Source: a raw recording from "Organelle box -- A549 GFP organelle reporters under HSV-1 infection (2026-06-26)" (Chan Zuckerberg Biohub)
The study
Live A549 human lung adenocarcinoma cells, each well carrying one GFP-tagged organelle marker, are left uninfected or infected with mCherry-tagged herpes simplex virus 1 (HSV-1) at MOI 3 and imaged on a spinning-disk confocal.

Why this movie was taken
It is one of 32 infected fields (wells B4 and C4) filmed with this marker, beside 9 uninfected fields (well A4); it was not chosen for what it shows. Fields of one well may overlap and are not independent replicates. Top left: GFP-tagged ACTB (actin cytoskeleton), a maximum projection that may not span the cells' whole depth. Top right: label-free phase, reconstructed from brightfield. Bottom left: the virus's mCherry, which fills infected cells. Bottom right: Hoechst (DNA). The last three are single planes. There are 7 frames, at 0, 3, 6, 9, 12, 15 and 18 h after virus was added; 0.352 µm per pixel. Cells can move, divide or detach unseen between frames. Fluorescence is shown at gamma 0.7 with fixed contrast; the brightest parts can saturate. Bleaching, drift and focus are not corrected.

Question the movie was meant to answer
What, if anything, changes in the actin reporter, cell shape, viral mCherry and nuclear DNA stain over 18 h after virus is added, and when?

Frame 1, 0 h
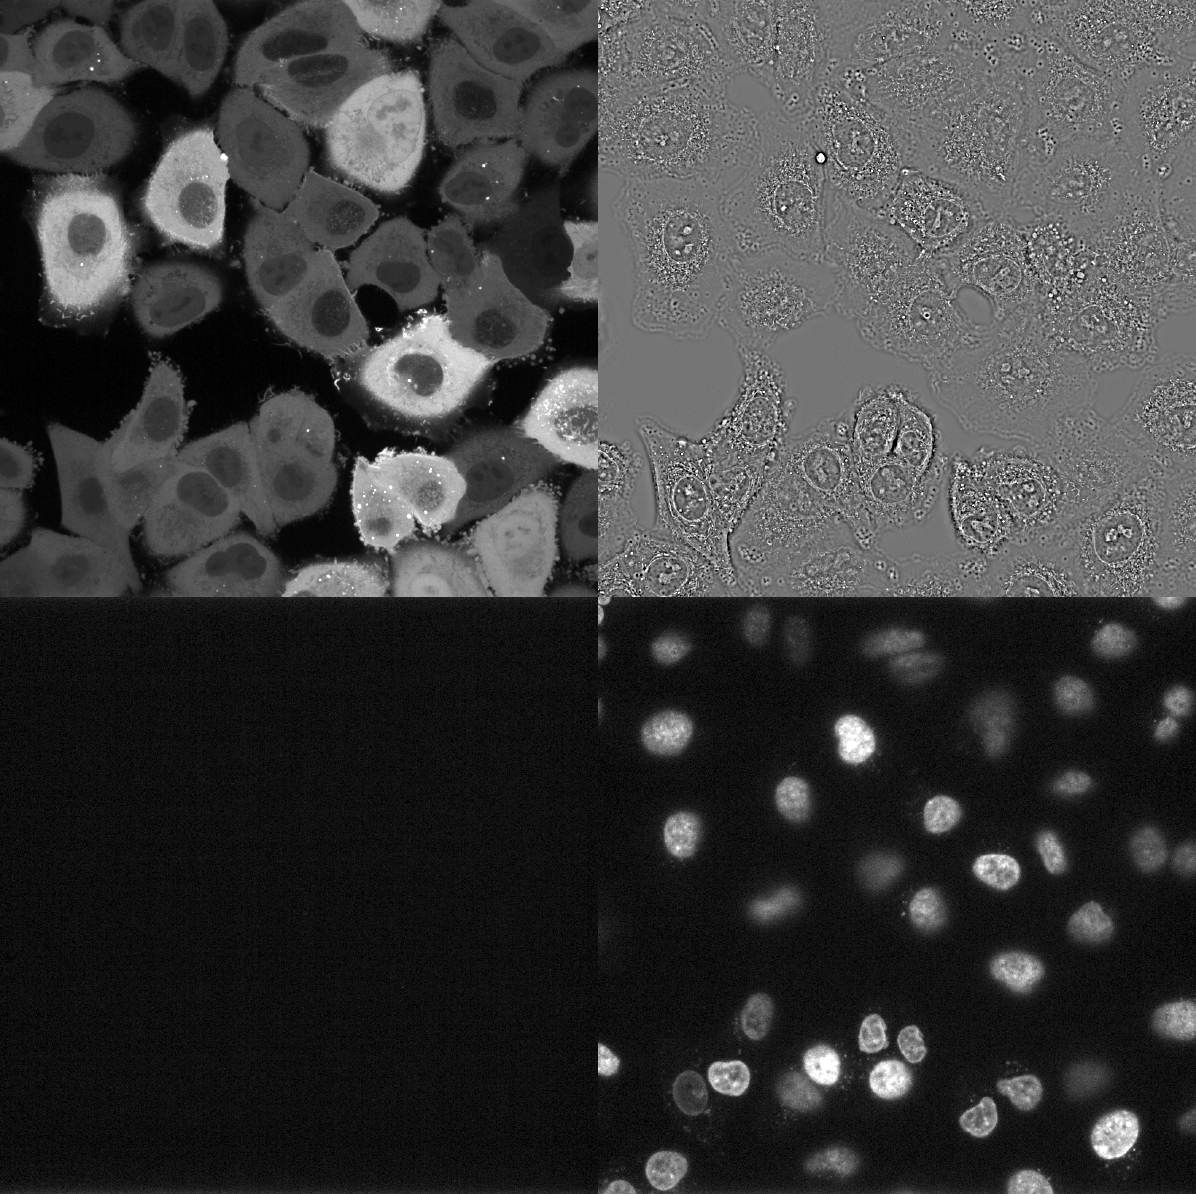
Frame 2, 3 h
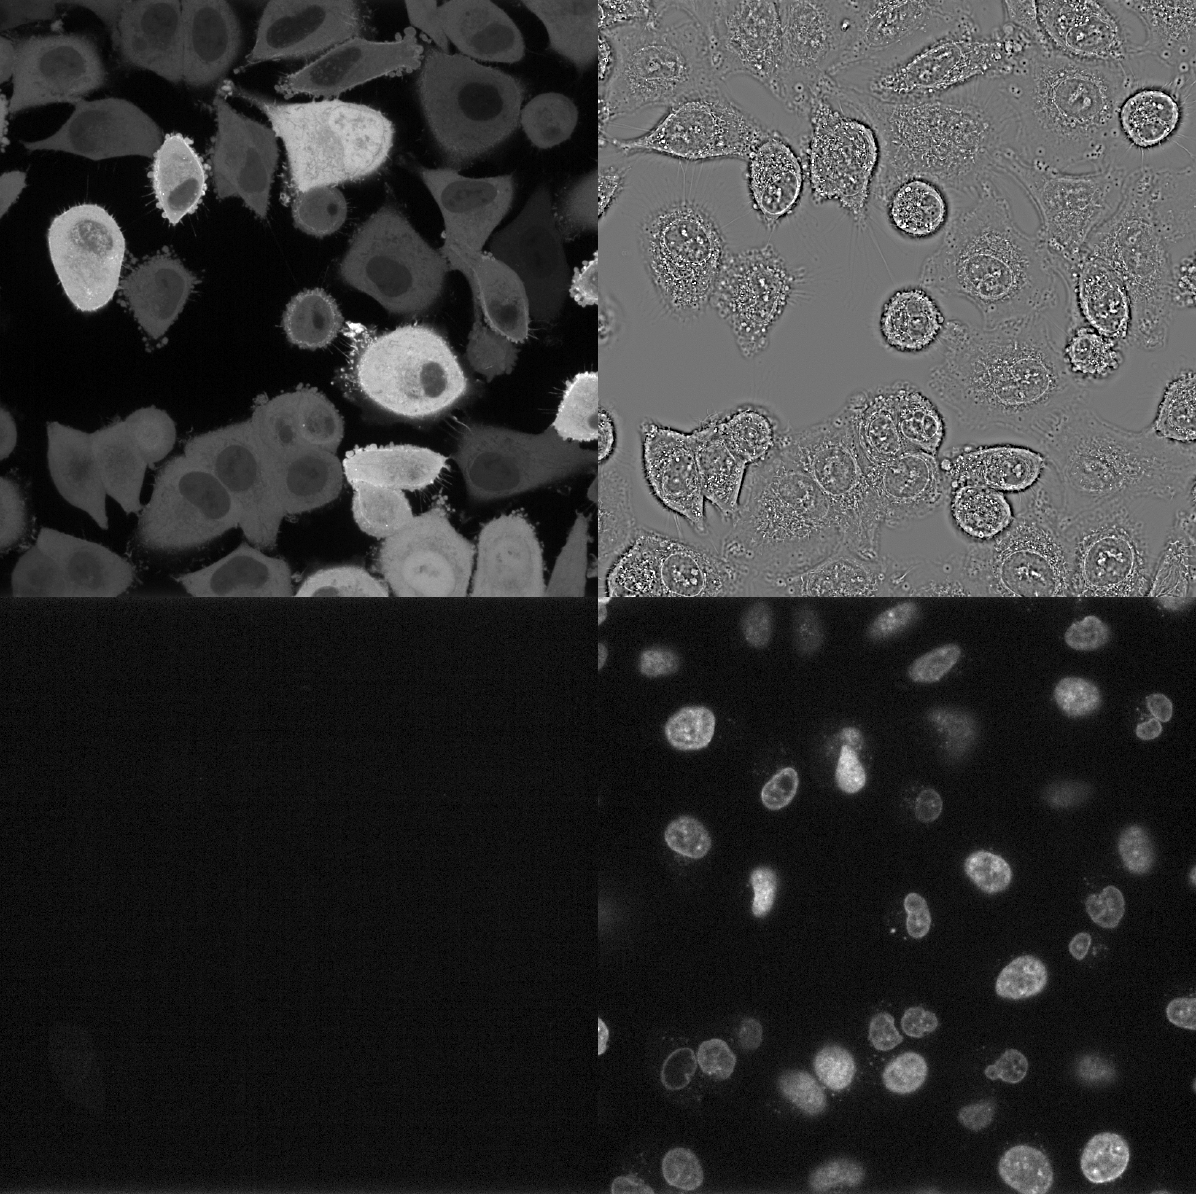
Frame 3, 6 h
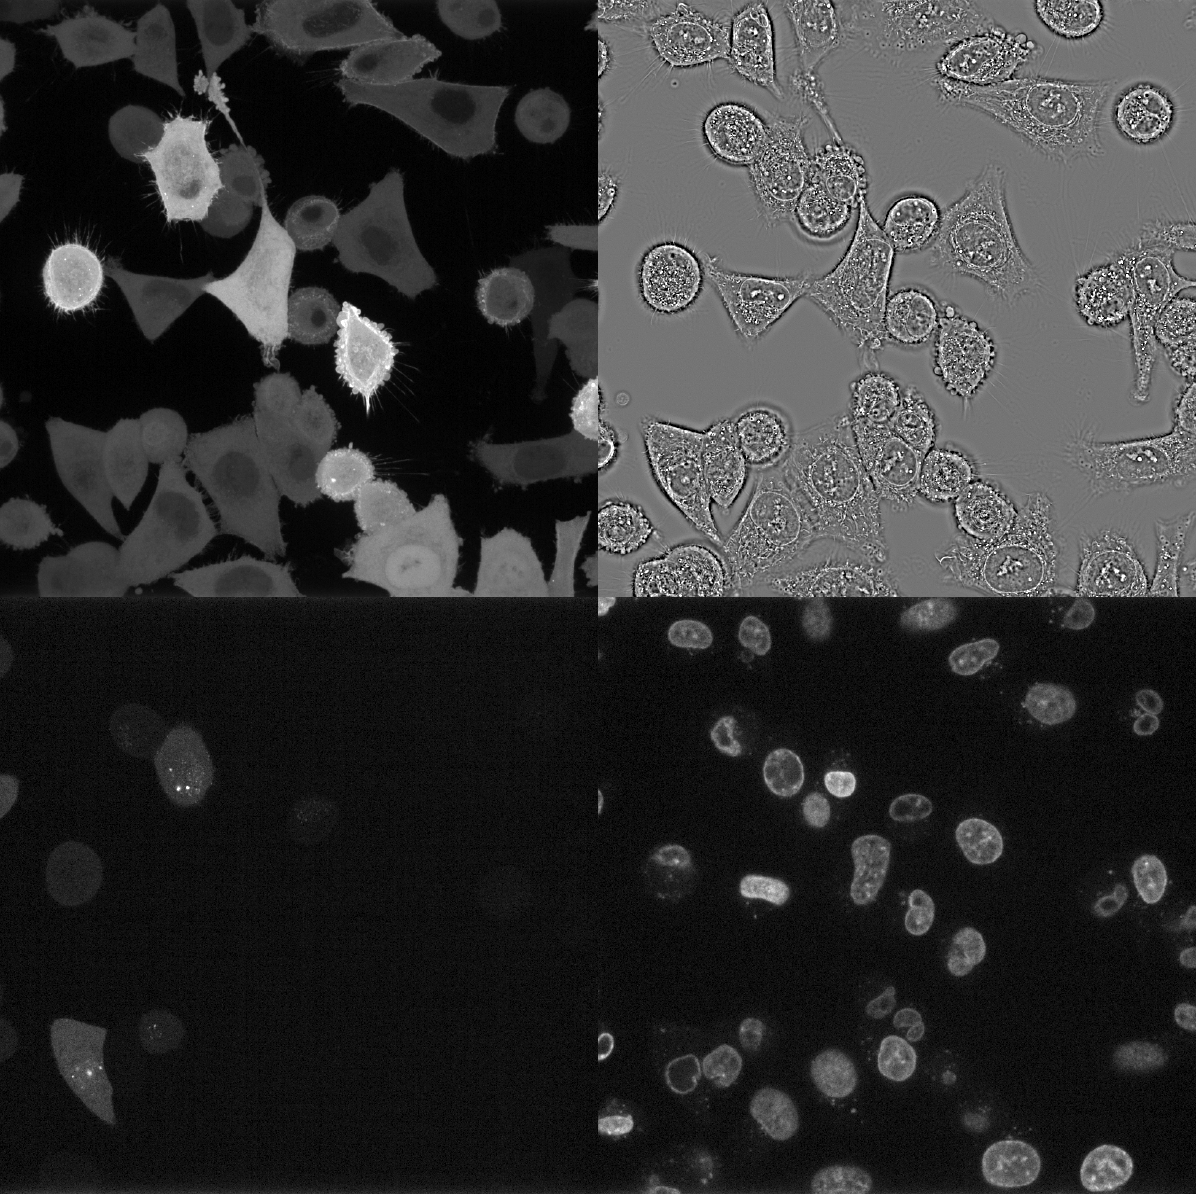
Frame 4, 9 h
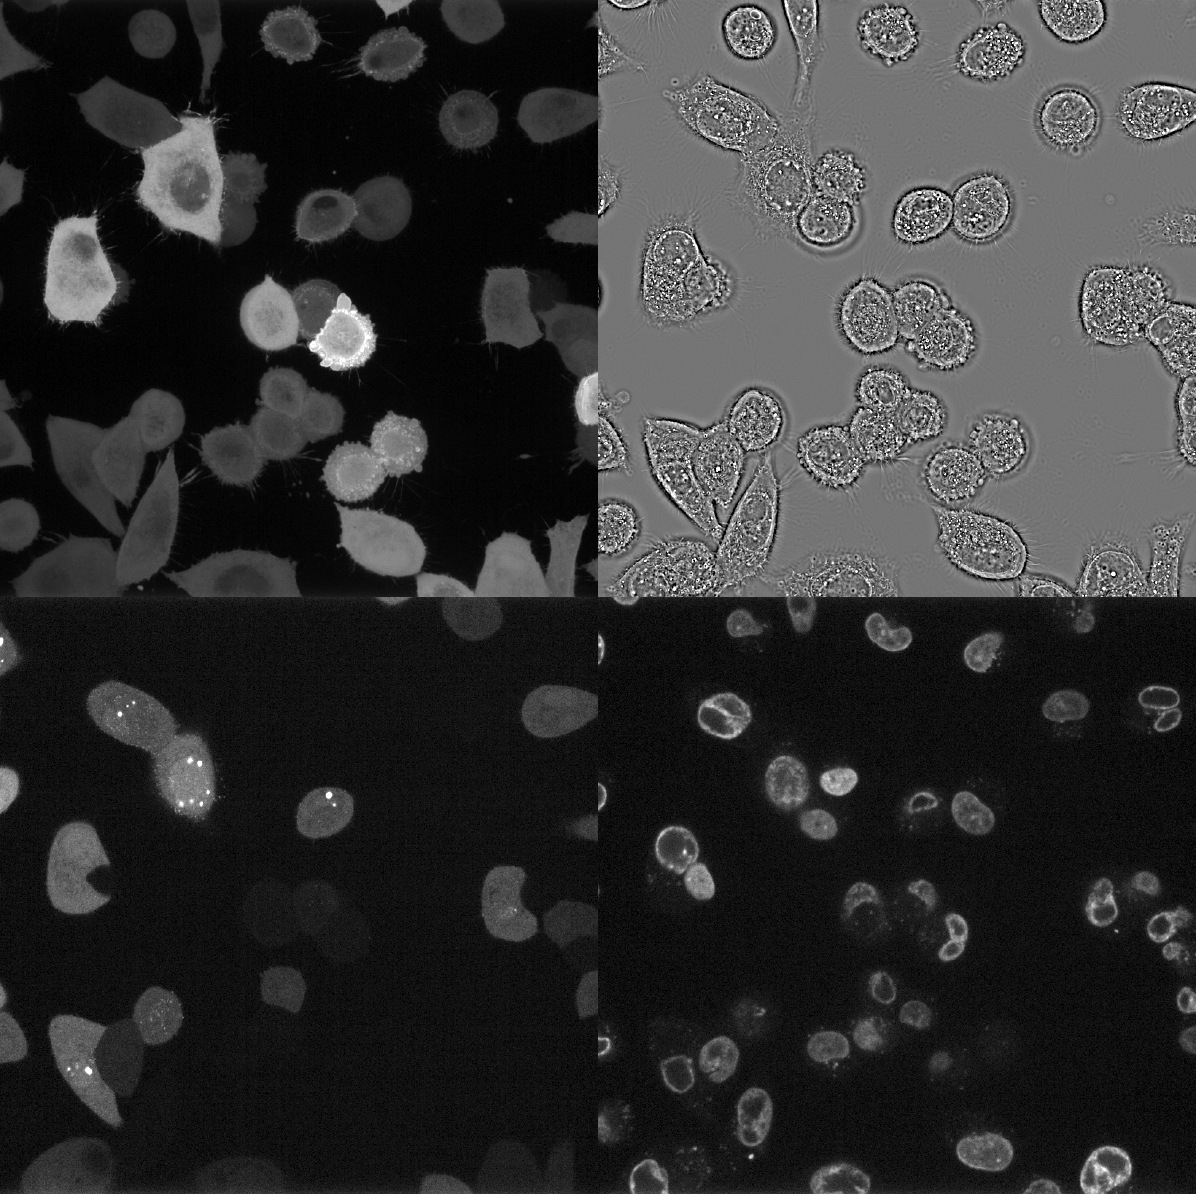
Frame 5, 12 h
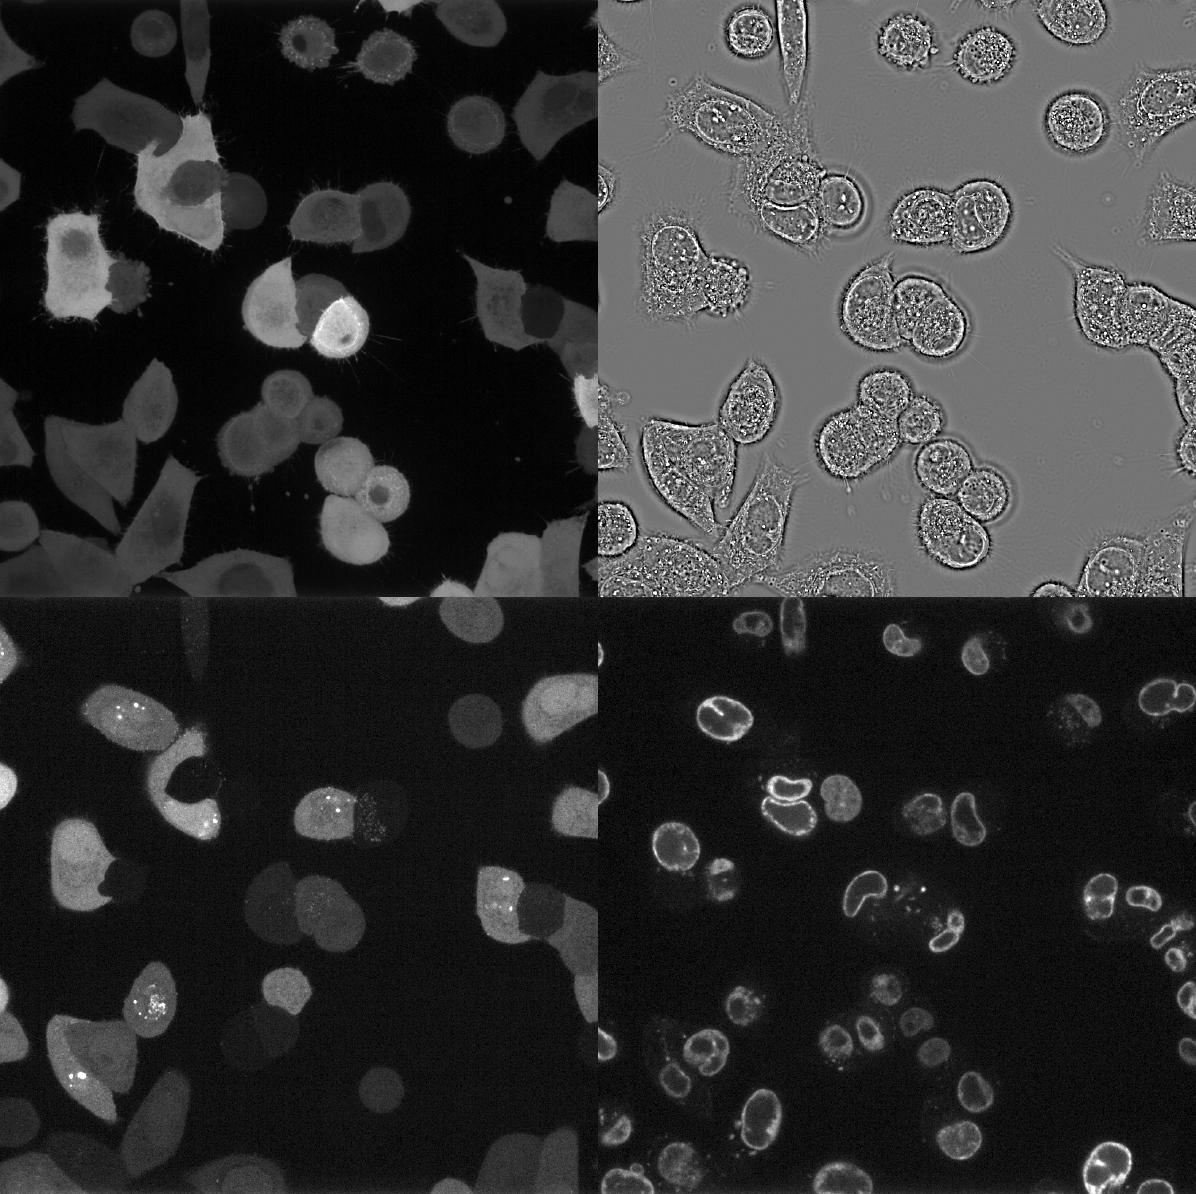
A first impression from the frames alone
Early rounding reverses in cells that are advancing in HSV-1 expression, and can recur. The frames show cells contracting within 3-6 h, mostly before visible mCherry. The left cell then respreads (about 1,430 to 400 µm² by 6 h, back to 700-800 µm² from 9 h) as its mCherry rises. The spiky cell contracts, recovers and collapses again by 18 h. HSV-1 rounding is usually described as a progressive cytopathic effect, so a fast first contraction followed by recovery suggests two processes: an early response to entry or inoculum, and a later virus-driven change. That split is inference.

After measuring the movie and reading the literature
Some herpes-infected cells shrink, then partly respread
Lung cells given herpes simplex virus shrink within about 6 hours, mostly before the viral marker shows, and four measured cells then partly flattened as the marker brightened; most cells stay small, and whether virus drives the flattening is untested.

Two limits come first. Cause is untested: no mock, UV-inactivated or entry-deficient condition is in the files, and the record does not say whether the control well had mock inoculum. And the automatic measure does not show that respreading is commoner with infection: 10 of 73 infected tracks gained over 30 % in area late, against 4 of 13 uninfected ones.

What is seen is still clear. The strong expresser at the left edge shrinks to a sphere of about 420 µm² at 6 h and covers 750–860 µm² from 9 h, as its mCherry more than triples. Brightness, position and its single nucleus argue that it is one cell, and phase and mCherry planes show the same change. The spiky cell goes 475, 726, 1,032 and finally 453 µm², though a neighbour overlaps it late. In the other infected well, one dim and one ordinary cell contract to about 300 µm² and re-extend to about 500 µm² as mCherry climbs. That makes four measured cells in two of four infected fields, all picked by eye; two further cases are visual only.

Early contraction is general at field level. Covered area falls by a third to two fifths by 6 h in four of four infected fields, and nearly doubles over 18 h in two of two uninfected fields. In well B the fall comes after 3 h. Among 45 tracks that contracted, 40 did so before mCherry was detected, a count that omits non-contracting cells and is helped by mCherry being nearly absent before 6 h. Two large B4_11 cells stayed spread while weakly positive.

Reversal is not general: the median infected cell is as small at 15–18 h as at 6–9 h, and 13 of 73 shrank further.

The proposed split, an early response to entry or inoculum and a later viral one, cannot be judged. Contraction time correlated weakly with mCherry onset (Spearman 0.25, p = 0.09). The simplest reading is early cytopathic rounding that begins before the reporter is visible, with shape still changing in attached cells.

Contraction followed by respreading is established for vaccinia, where it depends on F11 and RhoC-ROCK (PMC5425256). A holotomography study saw volume oscillation with vaccinia but not HSV, with no HSV time points between 0 and 8 h (PMC6249643). Ten searches of an open-access subset found no report of reversible HSV-1 rounding. What is left as new is modest: a few HSV-1-infected A549 cells show that sequence.

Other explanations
1. Inoculum or handling response with ordinary recovery: about 0.2. For: fast contraction, mostly before mCherry; some recovery. Against: uninfected well spreads over the same hours; most infected cells do not recover. Not excluded, because the record does not say whether well A4 received mock inoculum.

2. Two distinct virus-driven programmes, contraction then respreading, as in vaccinia: about 0.1. For: the form in three cells that stay respread (left, two B4_11). Against: not general; controls show area gains as often; no perturbation; 3 h sampling.

3. Wrong identity, mitosis or overlap as the whole explanation: about 0.05. Against: the left cell is bright, nearly stationary, keeps one nucleus whose Hoechst stain moves to the rim, with no metaphase figure at 6 h. Overlap does affect the spiky cell at 12–18 h.

4. Ordinary fluctuation of cell area unrelated to infection, as the source of the respreading alone: compatible with the main explanation and not excluded (controls 4 of 13 above 1.3).

5. Strong actin-GFP expression as cause: unlikely, since two dim or ordinary B4_11 cells do the same.

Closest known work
NEAREST, passages read: PMC5425256. Vaccinia contracts and blebs HeLa cells, maximal near 3 h 40 min, after which infected cells begin to respread; contraction needs F11 and RhoC-ROCK, and respreading tracks F11 loss. Same: contraction within hours, then respreading in infected cells. Differs: virus, cell type, generality, and a tested mechanism. Left as new: only that a few HSV-1-infected A549 cells show a similar shape sequence.

PMC6249643 (passages read): holotomography; volume oscillations with vaccinia but not HSV; HSV-1-GFP HeLa cells (MOI 10) showed CPE from 8–10 h. Differs: volume rather than area, and HSV sampled at 0, 8, 10, 12, 14 and 16 h, so a 3–6 h contraction could have been missed. Its negative for HSV weighs against a general HSV cycle.

PMC5676043 (passages read): single-cell HSV-1 tracking measuring size and roundness; the passages returned did not describe rounding reversal.

Openings only: PMC13431605, US3-dependent F-actin remodelling; PMC2882321, ICP0 dismantles microtubules. Possible mechanisms, not tests of reversal.

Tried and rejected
PROJECTION, AVERAGING, EXCERPTING. The GFP maximum projection can hide a dim cell beside a bright one and drop thin lamellae, so absolute areas, above all at 0 h, are unsafe. It does not explain the left cell: independent single-plane mCherry and phase also show a round outline at 6 h and a larger angular one later. Fixed-threshold GFP cover could fall with bleaching, but phase-texture cover falls too (C4_7 0.91 to 0.68 by 6 h; all four fields fall, controls rise). The 3 h interval is the archive's own; identity and shape between frames are unseen. Single-cell findings come from chosen cells.

REJECTED OR AGAINST. Partner threshold rows in a check include the left cell or neighbours and were discarded. Tracks contain wrong splits (left cell 411 µm² at 9 h in a check against 754) and serve only for population direction. Two values for the dim B4_11 cell failed (15 and 18 h). A C4_9 cell expanding from 9 to 12 h may be fused or merged and was set aside. Onset-class medians suggested that contraction follows onset; the direct test was weak, so this is not claimed. Saturation at most 0.12 % of GFP pixels. Hoechst is blurred at 0 h.

